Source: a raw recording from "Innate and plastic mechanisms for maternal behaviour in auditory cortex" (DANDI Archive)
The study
The authors imaged calcium in excitatory or inhibitory neurons of the auditory cortex of female mice during pure tones, recorded pup distress calls, and calls morphed to be faster or slower. The collection was made to ask how much of the cortex's sensitivity to pup calls is innate, and how experience with pups and oxytocin shape it.

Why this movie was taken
The mouse (C57BL/6) is a virgin female imaged 24 h after her first pup retrieval. Earlier, during co-housing with a mother and litter, slowed calls were played while her oxytocin neurons were inhibited with halorhodopsin. Here prototypical calls (those with the most common interval between syllables) were played; sound times are not stored. In vivo two-photon imaging, one grey panel: synapsin-driven GCaMP6f in neurons, brighter as calcium rises with firing. The clip runs 0 to 59.14 s (232 frames, about 3.9 per s), from raw frames 671-904 of 1220. A running mean of 3 frames (0.8 s) and 0.9 px smoothing blur fast changes; contrast is fixed, gamma 0.85, enlarged 1.5-fold. No motion or bleaching correction; scale not recorded; view may be rotated or mirrored.

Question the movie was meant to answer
Does fluorescence of neurons in this field change while prototypical pup calls are played, and if so in which cells and when?

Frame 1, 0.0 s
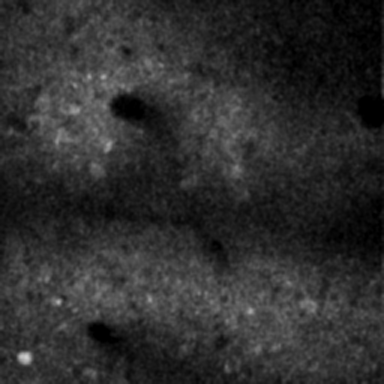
This is a patch of auditory cortex in which neurons express GCaMP6f from the synapsin promoter, so excitatory and inhibitory cells can both carry it. When a neuron fires, calcium enters through voltage-gated channels and binds the sensor, which brightens within tens to hundreds of milliseconds and then fades as pumps clear the calcium. Pup calls reach these cells through the thalamus, and local inhibition shapes how many cells fire and when. The recording asks whether prototypical calls drive them in a virgin that has just begun retrieving pups, after co-housing with her oxytocin neurons inhibited.

At this moment most of the signal comes from neuropil, the mesh of dendrites and axons, glowing diffusely with only a few faint cell bodies and small bright spots, probably processes, standing out. That fits sparse firing, although one frame cannot separate activity from sensor level. A round, evenly filled cell near one vessel is much brighter than the rest; it may be active, or may hold so much sensor, even in its nucleus, that it stays bright. The sharp black gaps are probably blood vessels, which lack GCaMP, and the broad dim bands are likely shadows of vessels nearer the surface, so dimness there does not mean silence.

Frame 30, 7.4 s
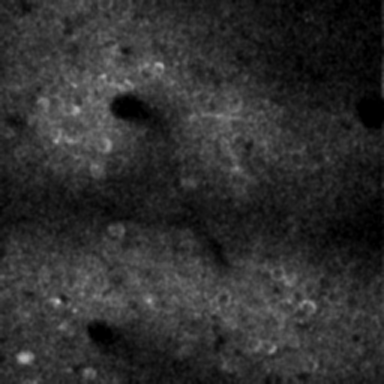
The filled neuron near the lower vessel probably fires a short burst early in this interval. It brightens by more than half between 1.5 and 2.3 s, then falls over several seconds to below its starting level by 6.1 s, as calcium entry followed by clearance would produce. A cell body at the upper left also brightens around 3.6 s and is faint again by 4.9 s.

The ring-shaped neuron below the broad vessel shadow behaves in the same way. Its place is empty at 5.6 s, a bright ring fills it from 6.4 to 6.9 s, and by 7.4 s it is already fading. Such cells look like rings because GCaMP6f fills the cytoplasm and is largely kept out of the nucleus.

A small shift in depth contributes to other changes. Near 5 s the whole field dims by several percent and the narrow central vessel changes outline, which calcium cannot explain, while a ring at the lower right sharpens and persists. By 7.4 s more outlines show near the upper vessel and at the lower right, with a thin straight process, probably a dendrite or axon.

Without sound times, none of this can be tied to a call, and the neuropil shows no field-wide surge.

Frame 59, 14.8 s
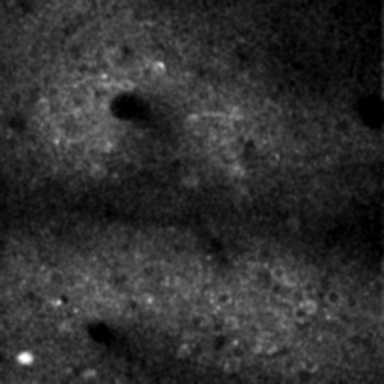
The very bright, filled neuron near the lower vessel fires strongly in this interval, and the ring-shaped neuron below the broad vessel shadow brightens with it. Both start to rise at about 9.2 s. The filled cell reaches the display limit within half a second, shows thin processes at its edge by 10.0 s, and then declines gradually through 14.8 s while staying well above its starting level. A fast rise with a slower fall over seconds fits a burst of spikes loading the cell with calcium, followed by pumps and buffers clearing it. Focus alone is a poor explanation: at 12.3 s the surrounding spots and vessels look much as at 7.4 s, yet this cell is far brighter.

The ring stands out several times more strongly than before, keeps its shape and place, and fades after 11.3 s. Two cells starting within about a quarter of a second could share an input, although averaging limits that timing and two cells can also coincide by chance.

The straight process disappears and returns, probably with small depth shifts. The neuropil shows no matching surge, so this was activity in a few cells rather than a population response, and whether a call drove it is unknown.

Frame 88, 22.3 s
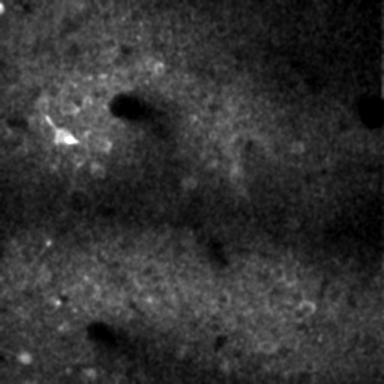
A neuron beside the upper vessel fires a strong burst near the end of this interval. Its place holds only a faint patch through 21.0 s, but by 21.5 s its angular soma and a tapering process, probably a dendrite, are filling with signal, which peaks near 22.0 s. Spikes spreading back into the dendrite would open calcium channels there too, lighting both together. A depth shift alone is unlikely, since nearby vessels and cells keep their places, although neighbouring cell outlines sharpen slightly.

A bright structure at the upper left corner rises and peaks with it, and a small spot below the broad vessel shadow has appeared by 22.3 s. Several cells or processes may therefore have been active within about a second, as shared input, perhaps a call, could produce; without sound times, spontaneous activity fits equally well. The neuropil around this neuron brightens by about 14%, while most of the field changes by only a few percent, so the rise is local; out-of-focus branches of the same cell would be enough.

The filled neuron near the lower vessel meanwhile continues its calcium decay, but not evenly. It rebounds by about a third near 16.4 s, perhaps through a few added spikes, before dimming again.

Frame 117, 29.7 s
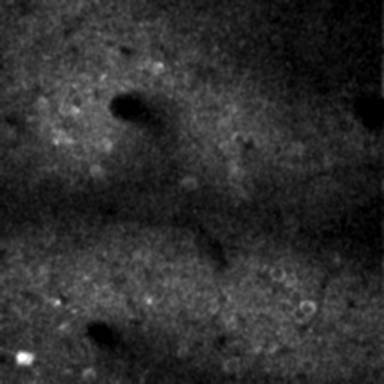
The neuron beside the upper vessel stops its burst and clears its calcium. Its soma loses at least half of its signal between the peak near 22.0 s and 23.6 s, and then fades more slowly to a faint patch over a further three to four seconds, while its process is barely visible at 23.6 s and gone by 24.8 s. Thin dendrites have more membrane per volume, so pumps probably empty them sooner. A depth shift may exaggerate the first drop, since neighbours blur at 23.6 s, but they recover by 24.8 s while this cell stays dim. The corner structure and small spot are also gone by about 23.6 s, so whatever they shared was brief.

The filled neuron near the lower vessel then fires again. It fades until about 27.3 s, surges through 28.4 s to a peak near 29.2 s, and is slipping back by 29.7 s. This comes about 19 s after its first large rise and strengthens the case that its brightness follows firing, not just high sensor content. The ring-shaped neuron below the broad vessel shadow brightens weakly from 28.2 to 28.9 s, again close to the filled cell's rise, but the upper neuron does not join them. The neuropil shows no surge, so activity remains sparse and cell-specific; a link to calls remains untestable.

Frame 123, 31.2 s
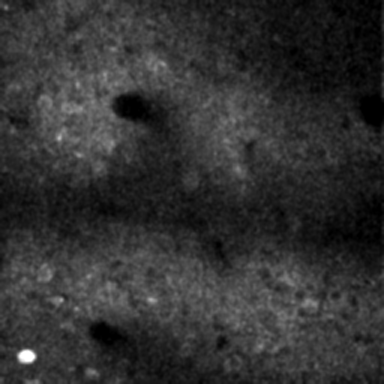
The tissue probably shifts slightly relative to the imaging plane here, so most changes reflect which parts of the cells are sampled rather than new firing. From 30.0 to 30.5 s the lower-right neuron loses its sharp ring, while other rings become clearer at the far left of the upper patch and above the lower-left vessel. The vessels also move a little and the central one changes outline, which brain movement explains better than calcium.

The filled neuron near the lower vessel stays very bright and becomes a smoother, fuller oval by 30.5 s. Continued calcium entry could contribute, but a better-centred slice through its soma would look similar. At 4.9 s it dimmed as rings sharpened, so depth may also have enlarged its recent surge, making that repeat weaker evidence for firing than I suggested.

A small spot left of the upper vessel brightens from 30.2 s, peaks around 30.5–30.7 s and fades by 31.2 s. It could be a brief calcium signal in a process, or a process crossing the plane. No neuropil surge suggests a population response.

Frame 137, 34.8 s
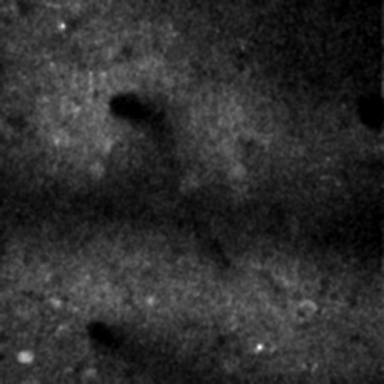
The brain moves abruptly near 33.5 s, when the filled neuron near the lower vessel appears doubled because averaging blends two positions. Before that, several lower-right neurons show clearer rings from 31.7 to 33.0 s. Afterwards most of those rings are weak, though one persists, and by 34.8 s the vessels have longer, altered outlines, so the plane probably now crosses a slightly different depth.

That makes the new signals at 34.3 s ambiguous. Two compact spots, at the upper left and lower right, and fine beaded processes, probably dendrites or axons, appear together. Shared input could load them with calcium, but processes entering the plane fit at least as well, given the movement just before. Both spots remain at 34.8 s, while some of the fine processes fade.

The filled neuron dims steadily from 31.2 s, before the jump, and is dimmer still by 34.8 s. Calcium clearance after its last rise is likely, with depth exaggerating the loss. The neuropil brightens by some 5 to 11% across the field near 34.1 s and is back by 34.8 s. That could be a brief shared calcium signal, but it coincides with the altered plane, so it is no secure sign of a population response.

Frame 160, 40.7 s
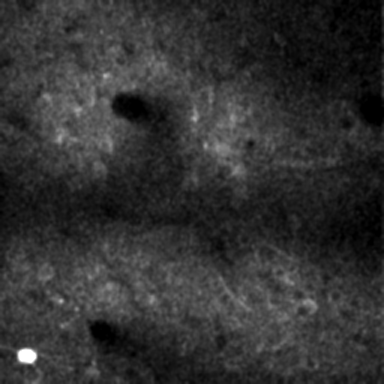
The filled neuron near the lower vessel fires another strong burst at the end of this interval, while nearby neurites light up. After a smaller rise that peaks near 36.6 s and is over by 38.4 s, it stays dim through 40.2 s and then reaches the display limit by 40.5 s, with thin processes visible at its edge by 40.7 s. Spikes loading the soma and neurites with calcium fit this best, though clipping prevents ranking this peak against the first. The main vessels hold their places, so a depth shift alone is unlikely, and another fast rise makes the one at 28.4 s more credible as firing than I later allowed.

Two small spots right of the upper vessel, probably neurites, light up together from 40.2 s. By 40.7 s long fine processes appear at the lower right and mid right, and the neuropil beside those spots brightens, by up to about 17%, against roughly 3 to 10% elsewhere. This is the widest coincident change so far and could reflect shared input, perhaps a call. But the central vessel's outline fades, so some processes may simply have entered the plane.

Earlier, a small round body above the lower vessel brightens only around 35.6 s, perhaps a brief calcium signal. The two spots from 34.3 s are largely gone by then.

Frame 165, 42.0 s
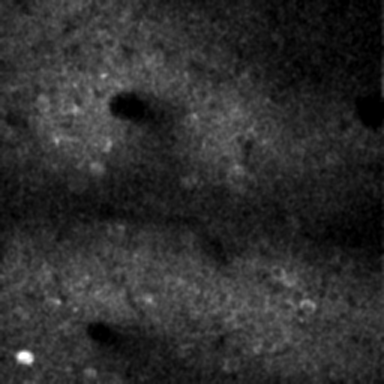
The plane of tissue being sampled probably returns towards its earlier depth, so the widespread brightening at 40.7 s now looks less like a shared response. The long fine processes at mid right and lower right persist to about 41.2 s and are mostly gone by 41.5 s, as the neuropil patch beside the upper vessel fades. Over the same time the small vessel to its right lengthens, the central vessel's outline returns, and the lower-right neuron resolves into a cleaner ring. Calcium clearance could dim the processes, but not reshape vessels.

The filled neuron stays intensely bright to 41.2 s, then shrinks and dims by 42.0 s. This drop is quicker than its earlier decay over several seconds, so movement probably exaggerated its surge, which I credited too fully to firing; some real calcium rise remains plausible.

A ring-shaped neuron below the broad vessel shadow appears at 41.2 s, is clear through 41.7 s and weakens by 42.0 s. A brief calcium transient or a passing slice through its soma would both fit.

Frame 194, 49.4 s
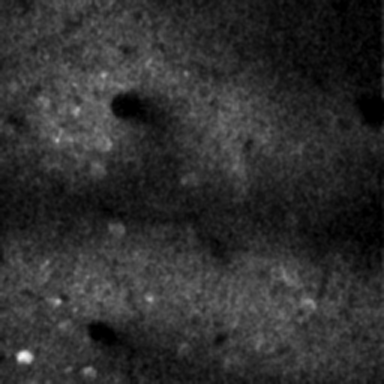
Firing, if that is what these signals report, stays sparse, with the same few structures pulsing repeatedly. The two spots right of the upper vessel light up together at 42.5, 44.8 and 46.3 s, each time fading within about a second, and they are gone by 47.6 s. They return to the same places while the main vessels barely move, so calcium transients fit better than drift. Such tight pairing suggests two parts of one neurite, or two processes sharing input. At 44.8 s a small body above the lower vessel brightens with them, and at 45.6 s a small bright structure appears above the upper vessel and fades by 46.9 s.

The neuron below the broad vessel shadow shows two separate rises, from 46.1 s and again from 48.1 s, each decaying over about a second; it is faint by 49.4 s. The filled neuron also rises modestly near 44.0 and 46.6 s and more strongly from 48.1 s. Its last two rises begin close to those of the ring-shaped cell, as they did near 9.2 s, which hints at shared input, though slight tissue movement cannot be excluded. The lower-right ring loses definition by 49.4 s, so depth may contribute there.

The neuropil shows no surge, so there is no population response to link to calls.

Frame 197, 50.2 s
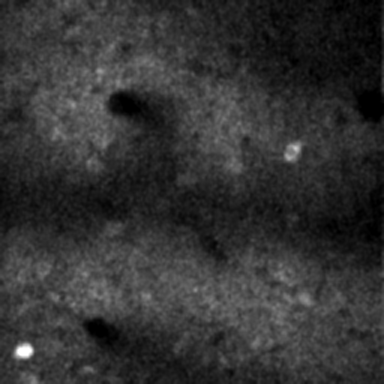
A neuron to the right of the small upper vessel probably begins firing here. Its place is indistinguishable from neuropil at 49.4 s, a faint ring shows at 49.7 s, and by 50.2 s the ring is bright with a dark centre, as expected when calcium rises in cytoplasm whose GCaMP6f is largely kept out of the nucleus. Averaging would stretch even an abrupt onset into a ramp like this.

The tissue moves during the same second, however. All the vessels drift together, and the fine spots beside the upper vessel, the cell below the broad vessel shadow and the lower-right ring all fade or blur, so the plane probably changes depth. This neuron could have entered it already bright, although it far outshines most other cell bodies.

The filled neuron also brightens and becomes a fuller oval, as it did during the shift near 30.5 s, so added calcium and a better-centred slice are hard to separate. The neuropil brightens by about 10% in the lower field and in the dark shadowed areas, but not at the upper left. Coming with the drift, this uneven rise is more likely a change of plane than a population response.

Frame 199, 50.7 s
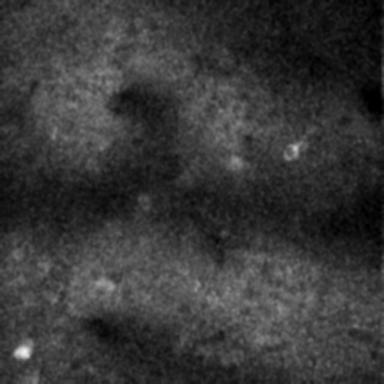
The tissue moves quickly in depth, so the plane now cuts different parts of the same cells. The upper and lower vessels still have sharp, black cross-sections at 50.4 s, but by 50.7 s both are shallow and diffuse, and the central vessel changes outline. Calcium cannot do that. The glow of the lower field and of the dark upper right rises by up to about a quarter at the same moment, so this brightening follows the plane rather than firing alone.

The neuron right of the small upper vessel shows a thin process leaving its soma at 50.4 s, probably a dendrite. By 50.7 s its ring is thinner and its brightest point lies at the base of that process. Signal in both soma and process at successive depths suggests the cell is calcium-loaded throughout, or rich in sensor, but when it began firing is now less certain.

A faint ring within the broad vessel shadow and a patchy body above the lower vessel appear at 50.7 s, while lower-right cells fade. These are probably cells entering and leaving the plane. The filled neuron shrinks and dims too fast for calcium clearance alone, so its rise at 50.2 s is weak evidence for firing.

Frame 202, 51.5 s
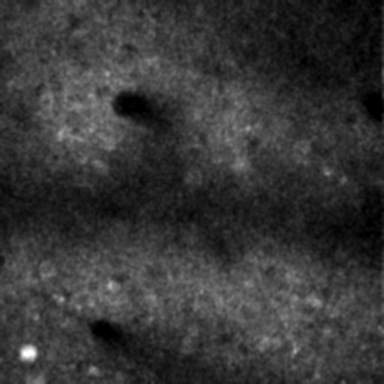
The tissue is settling back towards its earlier depth, so the plane leaves the cells it briefly cut and returns to others. The upper and lower vessels regain compact, black cross-sections, mostly between 51.2 and 51.5 s. The ring in the broad vessel shadow lasts to 51.2 s and is then lost, while the patchy body above the lower vessel shrinks to a small spot.

The neuron right of the small upper vessel dims to a thin ring by 50.9 s and is only a faint patch by 51.5 s. GCaMP6f could lose some signal this quickly after a short burst, but this cell appeared and vanished with the displacement. I was therefore too ready at 50.2 s to call its appearance probable firing; it may be a calcium- or sensor-rich cell just outside the usual plane.

The filled neuron becomes rounder and fuller, as a better-centred slice would. Small spots farther right and a faint ring at lower left are probably also entering the plane. The neuropil is still some 9 to 21% brighter than before the movement, even in the shadowed areas. Shared activity during a bout of movement could contribute, but an altered plane would do the same, so no population response can be claimed.

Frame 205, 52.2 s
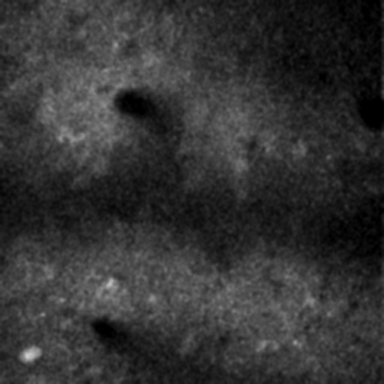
The brain keeps moving, so the plane again cuts different parts of the cells and no neuron gives clear evidence of new firing. The upper vessel's shadowed tail lengthens and curves, and the vessel at the right edge presents a larger, rounder profile by 52.2 s, which calcium cannot cause. The settling I described at 51.5 s was therefore only a passing stage.

Soma outlines are lost over the same steps: the faint rings at the lower left and right of the upper vessel dissolve into smoother neuropil, and the pair of small spots farther right, probably neurites, is nearly gone by 52.0 s. The filled neuron flattens into a slanted oval and dims, mostly after 51.7 s. Calcium clearance may contribute, but its earlier declines took several seconds, so an off-centre slice fits better.

The small body above the lower vessel brightens at 51.7 s and stays visible, which could be a brief calcium rise or a fuller slice of it. The neuropil loses part of its extra glow, falling to about 6 to 10% above its level before the movement.

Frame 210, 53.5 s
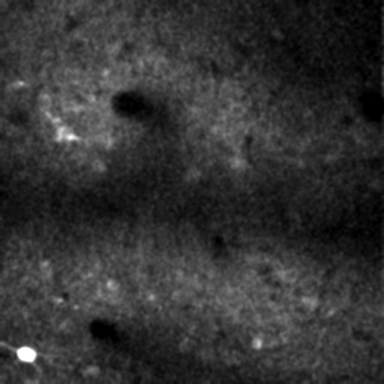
The filled neuron near the lower vessel probably fires another strong burst here, shortly after the neuron beside the upper vessel becomes active. The upper cell brightens first, from 52.7 s; by 53.3 s its angular body and tapering process stand out, much like the burst at 22.3 s. The filled neuron is still dim at 52.7 s, climbs steeply by 53.3 s and by 53.5 s is intensely bright with thin neurites leaving it, as spikes loading soma and processes with calcium would produce.

The tissue is also shifting: the upper vessel loses its long tail and the central one shrinks to a compact profile, mostly by 53.3 s. Depth probably sharpens both cells, but the filled neuron's last rise comes as the vessels nearly hold still, which favours calcium.

A compact spot at the lower right, close to where one lit up at 34.3 s, and a small structure at the far upper left are also bright by 53.5 s. Such close timing across several structures could reflect shared input, perhaps a call, or coincidence, and movement may have brought some of them into the plane. The neuropil stays roughly 3 to 13% above its level before the movement, without a sharp rise to match these bursts.

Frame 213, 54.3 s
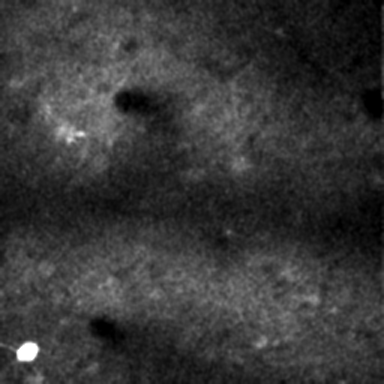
The filled neuron near the lower vessel probably remains loaded with calcium from its burst, its soma at the display limit throughout, so further firing or early clearance would be hidden. Its profile becomes larger and rounder by 54.3 s. The neurite on the side away from the vessel stays visible while the fine one below is lost, which fits a different slice through the same cell better than a new burst.

The neuron beside the upper vessel dims after 53.8 s. Its long tapering process fades first, as it did after 22.3 s, and short branches stand out on the opposite side by 54.3 s. Thin dendrites may be clearing calcium sooner than the soma, but the new branches suggest that the plane now cuts other dendrites of a still-bright cell.

Tissue movement is supported by the central vessel fading from 54.0 s, while the lower-right spot and the small structure at far upper left weaken. The neuropil climbs to some 12 to 21% above its level before the movement, in shadowed areas as well. The rise coincides with the renewed displacement, so a changed plane probably explains much of it, but a shared calcium signal cannot be excluded.

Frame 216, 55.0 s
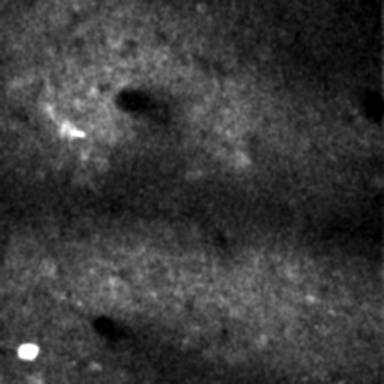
The neuron beside the upper vessel is still loaded with calcium, about two seconds after it first brightened. Its long tapering process, only a faint patch at 54.3 s, is traceable again by 54.5 s and strengthens through 55.0 s, while the soma and the short stub on its other side merge into one brighter, pointed body. Renewed spiking could refill soma and dendrite together, but a returning plane of section may contribute, since the central vessel regains some of its outline over the same steps. The fading I partly credited to dendritic clearance at 54.3 s may therefore have been displacement.

The filled neuron stays at the display limit, so neither further firing nor early decay can be read from its soma. It becomes a slightly flatter oval and its remaining neurite is lost by 54.8 s, which fits a shifted slice, though clearance from a thin process is possible.

The neuropil is now brighter than at any earlier time at the upper left, where it is about 30% above its level before the movement, against 16 to 23% elsewhere. The extra brightness surrounds the active upper neuron, as it did at 22.3 s, so that cell's branches or local input may add to it. The field-wide part comes with the largest sustained displacement, so it is not secure evidence of a population response.

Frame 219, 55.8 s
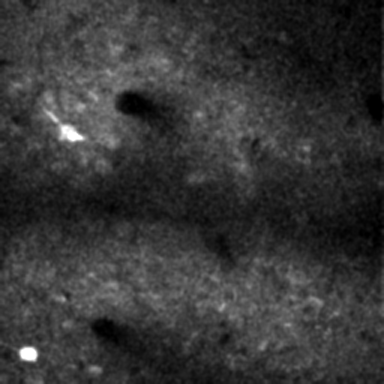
The neuron beside the upper vessel still holds high calcium about three seconds after it first brightened, whereas its burst at 22.3 s had lost at least half its signal about 1.6 s after its peak. Continued spiking, or a larger initial load, would explain this. Its soma changes from an irregular, two-lobed body into a fuller, pointed one by 55.8 s, and its process narrows into a crisp, straight line, probably a dendrite joining the soma. That sharpening suggests a better-placed slice, although some fresh calcium may be added.

Tissue movement is evident by 55.8 s: the central vessel lengthens, a small dark gap returns to the right of the upper vessel, and the lower-right spot gives way to a faint ring. Another faint ring appears farther right of the upper vessel, in the place of the neuron that was bright at 50.2 s; entry into the plane or the start of a calcium rise would both fit.

The filled neuron stays at the display limit but its profile shrinks slightly, so early calcium clearance and an off-centre slice both fit. The neuropil falls back to about 9 to 18% above its level before the movement as the displacement eases.

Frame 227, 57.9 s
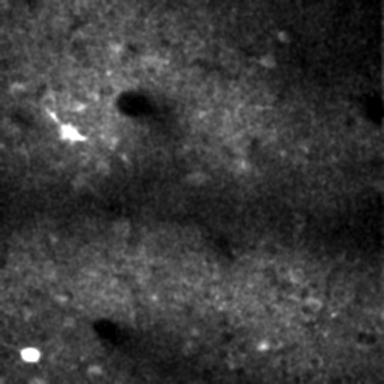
Two ring-shaped neurons probably fire briefly and almost together here. One lies farther right of the upper vessel, in the same place as the neuron that was bright at 50.2 s; the other lies at the lower edge of the broad vessel shadow. Both brighten by 56.1 s and peak near 56.6 s. The first is largely gone by 57.3 s, while the second fades more slowly to a faint patch by 57.9 s. The dark nuclei and fast rise with slower fall suit short calcium transients, and the repeat makes firing at 50.2 s more plausible than I allowed at 51.5 s.

The neuron beside the upper vessel does the reverse: its soma dims and its process nearly vanishes by 57.1 s, then both return strongly by 57.9 s. Clearance followed by a new burst would fit, but this opposite timing could also reflect one brief depth excursion, although the main vessels change only modestly.

A lower-right spot strengthens through 57.9 s. The filled neuron stays at the display limit. Neuropil around the upper neuron brightens again, to about 28% above its level before the movement, while the lower field stays near 15%. This second rise is concentrated around the recovering cell, which local activity would explain better than a response across the population.

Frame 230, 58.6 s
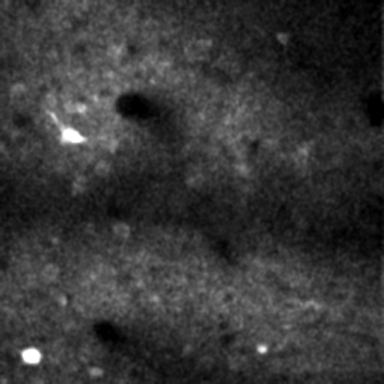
The neuron beside the upper vessel keeps its high calcium about six seconds after it first brightened, so the dip near 57.1 s did not mark a lasting end to its activity. Its soma stays at the display limit and smooths into a fuller wedge, while its straight process thins and dims between 58.1 and 58.6 s. Faster clearance from a thin dendrite would fit, but so would a slightly different slice.

Slow tissue drift is the likelier cause of many other changes. The upper vessel shifts a little and its shadowed tail curves further, as the lower-right ring flattens into a streak and a small spot below that vessel fades. A ring below the broad vessel shadow becomes clearer, and a diffuse patch brightens from 58.4 s at the place of the neuron farther right of the upper vessel that was bright near 56.6 s; weak calcium rises or a shifted plane would both fit. The compact lower-right spot keeps strengthening.

The filled neuron stays at the display limit, so its firing cannot be judged. The neuropil dims but is still some 9 to 19% brighter than before the movement, so it shows no new surge.

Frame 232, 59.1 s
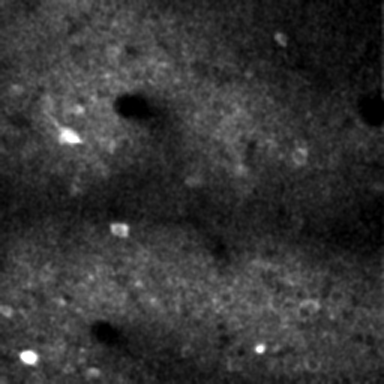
The ring-shaped neuron below the broad vessel shadow probably fires as the clip ends. Its outline is already in place but faint at 58.6 s, then brightens steeply through 58.9 and 59.1 s while keeping a dimmer centre, as calcium rising in the cytoplasm around a sensor-poor nucleus would produce. It gains far more signal than any other soma.

The neuron farther right of the upper vessel resolves from its diffuse patch into a thin ring and gains about 30% between 58.6 and 58.9 s. These are the two cells that brightened together near 56.6 s, so a shared input is possible. Tissue movement still contributes, however: the whole field drifts slightly, more of the right-edge vessel comes into view, and the lower-right streak becomes a ring again. A better-placed slice could explain the weaker cell's gain. The compact lower-right spot is now brighter than at any earlier time shown.

The neuron beside the upper vessel dims slightly and its process fades, through early clearance or an off-centre slice. The filled neuron stays near the display limit. The neuropil falls to about 6 to 10% above its level before the movement, so the clip ends with activity in individual cells rather than a field-wide rise, and without sound times none can be assigned to a call.

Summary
In this patch of auditory cortex, spikes admit calcium that brightens GCaMP6f, and pumps then clear it over about a second or more. For the first 49 s, clear activity was confined to a few cells and processes over a neuropil that varied by only a few percent, with brief or local rises of up to 17%.

The filled neuron near the lower vessel was the most active candidate. It rose near 2.3 s, steeply from 9.2 s with decay over seconds, again from about 28 and 40.5 s with movement contributing, more weakly at several other times, and once more by 53.5 s, remaining near the display limit to 59.1 s. The ring-shaped neuron below the broad vessel shadow pulsed at about 6.7, 9.7, 28.4, 41.7, 46.6, 48.6, 56.6 and 59.1 s, often starting close to a rise of the filled cell. Two small spots right of the upper vessel lit together four times between 40.5 and 46.3 s. The neuron beside the upper vessel lit its soma and process at 22.0 s, then brightened from 52.7 s and stayed bright, apart from a dip near 57.1 s.

Brain movement near 33.5 s and from 50 s on changed which cells were sampled. The neuropil was then up to 16 to 30% brighter, with broad peaks near 51 and 55 s and one around the upper neuron near 58 s. Much of this followed displacement. A neuron farther right of the upper vessel lit at 50.2 s, during movement, and again at 56.6 s in the same place, which makes firing more plausible.

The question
The movie answers this partly. Fluorescence does change in particular cells: the filled cell, the ring below the broad vessel shadow, the cell beside the upper vessel and the paired spots, at the times above. The filled cell's rise at 9.2 s and the repeated pulses of the ring and spots before 49 s are the cleanest, because surroundings barely changed. Several other changes, including those near 31 and 50 s, could be depth shifts; in other work, axial shifts of several micrometres cause intensity changes in small structures (PMC7318612).

Whether calls caused any of this cannot be answered, since sound times and a silent baseline are missing. No clear regular rhythm stands out in the first 49 s to suggest a repeated stimulus. The filled neuron also surges repeatedly in two other recordings of this mouse, including one with tempo-morphed calls, so its bursts are not specific to this clip. One animal also cannot show an effect of oxytocin-neuron inhibition or experience.

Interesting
1. The filled neuron lacks the dark nucleus seen in ring-shaped cells. GCaMP may have entered its nucleus, which in cultured cortical neurons is treated as a hallmark of sensor side-effects (PMC9699699), or the plane may miss the nucleus. I am moderately sure of the filled appearance, but not of the cause. A depth stack, nuclear stain and targeted electrical recording would test this.

2. The neuron beside the upper vessel lost at least half its signal about 1.6 s after its first peak but was still bright over six seconds after its second rise began. Prolonged firing or a change in network state is possible. Confidence is low to moderate, because depth also varied. Motion-corrected imaging with a calcium-insensitive red marker and sound times would help separate these.

3. More somata and the neuropil were bright in the last nine seconds, during strong movement. Arousal or locomotion might raise excitability and move the brain, or the plane may simply cut brighter tissue. Confidence is low. In another recording of this mouse the neuropil swings by up to about 10% with little sideways movement, so a real shared signal is possible. Pupil and running records, with volumetric imaging during calls and silence, would test it.

4. The filled cell and the ring below the broad vessel shadow rose close together near 9.2, 28.2, 46 and 48.1 s, more often than shifted copies of their traces would. Shared input is possible, but so is shared movement. Confidence is low to moderate; sound times and longer, motion-corrected recordings would test it.

